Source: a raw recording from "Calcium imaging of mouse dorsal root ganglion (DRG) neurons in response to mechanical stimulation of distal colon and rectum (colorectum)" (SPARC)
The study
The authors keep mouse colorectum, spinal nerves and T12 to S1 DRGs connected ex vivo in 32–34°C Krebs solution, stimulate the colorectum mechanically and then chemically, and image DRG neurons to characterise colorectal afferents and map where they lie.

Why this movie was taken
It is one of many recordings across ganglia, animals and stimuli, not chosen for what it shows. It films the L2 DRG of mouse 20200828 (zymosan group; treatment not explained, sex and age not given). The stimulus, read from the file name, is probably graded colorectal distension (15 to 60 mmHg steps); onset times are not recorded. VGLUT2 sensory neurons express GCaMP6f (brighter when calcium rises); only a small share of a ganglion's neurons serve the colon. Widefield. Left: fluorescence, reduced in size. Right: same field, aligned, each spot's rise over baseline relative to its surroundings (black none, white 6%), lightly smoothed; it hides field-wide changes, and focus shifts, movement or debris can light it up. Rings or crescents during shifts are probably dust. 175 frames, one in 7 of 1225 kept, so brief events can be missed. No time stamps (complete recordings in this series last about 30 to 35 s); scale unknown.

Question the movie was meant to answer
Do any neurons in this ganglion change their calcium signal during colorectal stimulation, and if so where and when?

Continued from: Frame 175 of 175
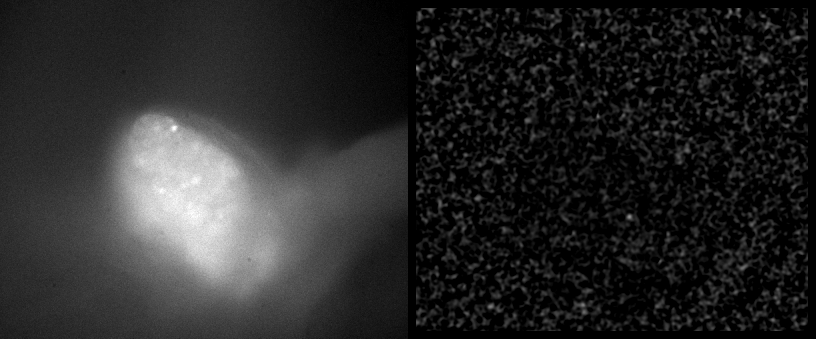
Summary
The L2 DRG holds sensory cell bodies whose peripheral axons include colorectal afferents. Distension opens mechanically gated channels in their endings; spikes that invade the soma admit calcium, which GCaMP6f reports. The ganglion was pulled aside and held four times (frames 8–31, 40–64, 73–97 and 105–129), each for about 4 to 5 s with rests of about 1.5 s, and stayed near its starting position afterwards. Movement of the nerve or root against the ganglion was larger in the later holds. Similar four-step holds occur in recordings named as distension and were absent from one fluid-flow recording, and 5 s pressure steps are used in a closely similar preparation (PMC6513768). They are therefore probably the 15 to 60 mmHg steps. During them no soma gave a convincing response; streaks and patches at the trunk border and far pole followed the tissue's position.

One neuron between mid-ganglion and the far pole then brightened by about 12% (frames 157 to 160, about 27 to 32 s), roughly five seconds after the last hold ended. It dipped and recovered twice, then faded in place, with about 45% of its peak left at frame 175. It probably fired a short, irregular discharge.

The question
Partly answered. One neuron very probably changed its calcium, inside the ganglion between mid-ganglion and the far pole, from frame 157 to the end. Its compact shape, fixed position, visibility in the fluorescence itself and slow fade argue against movement or debris, as does a signal at the same place in a second recording of this ganglion. However, it was silent through all four probable distension steps and fired after them. No other soma responded convincingly; frames 33, 78 and 128 show only diffuse patches that fit displacement. So no response during colorectal distension was identified here, provided the holds do mark the steps; no pressure record confirms this. Weak, deep, brief or ganglion-wide responses could have been missed.

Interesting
1. The neuron's timing was not reproducible. In the second recording, with nearly the same four holds, the same site brightened within about a second of the first shift, rose again near the second, and was silent in the last two. Chance bursting, or a colonic afferent that adapts and sometimes after-discharges, could do this. Confidence is high that the cell was active and low on cause. Repeated pressure-logged ramps, no-stimulus recordings and retrograde tracing from the colon would test it.

2. The neuron's signal fell by about a third around frames 163 to 164 and again around 167 to 168, recovering each time within about 0.2 s while nearby cells stayed steady. Renewed spiking is the likeliest cause. Confidence is moderate. Full-rate raw traces with simultaneous intracellular recording would show whether spikes match.

3. The ganglion's movement may itself report the stimulus. Confidence is fairly high that the holds follow the distension protocol and low on whether the pull can excite axons. Logged pressure beside dust-to-tissue displacement would test the first; pinning the nerve, or pulling it gently without distension, would test the second.

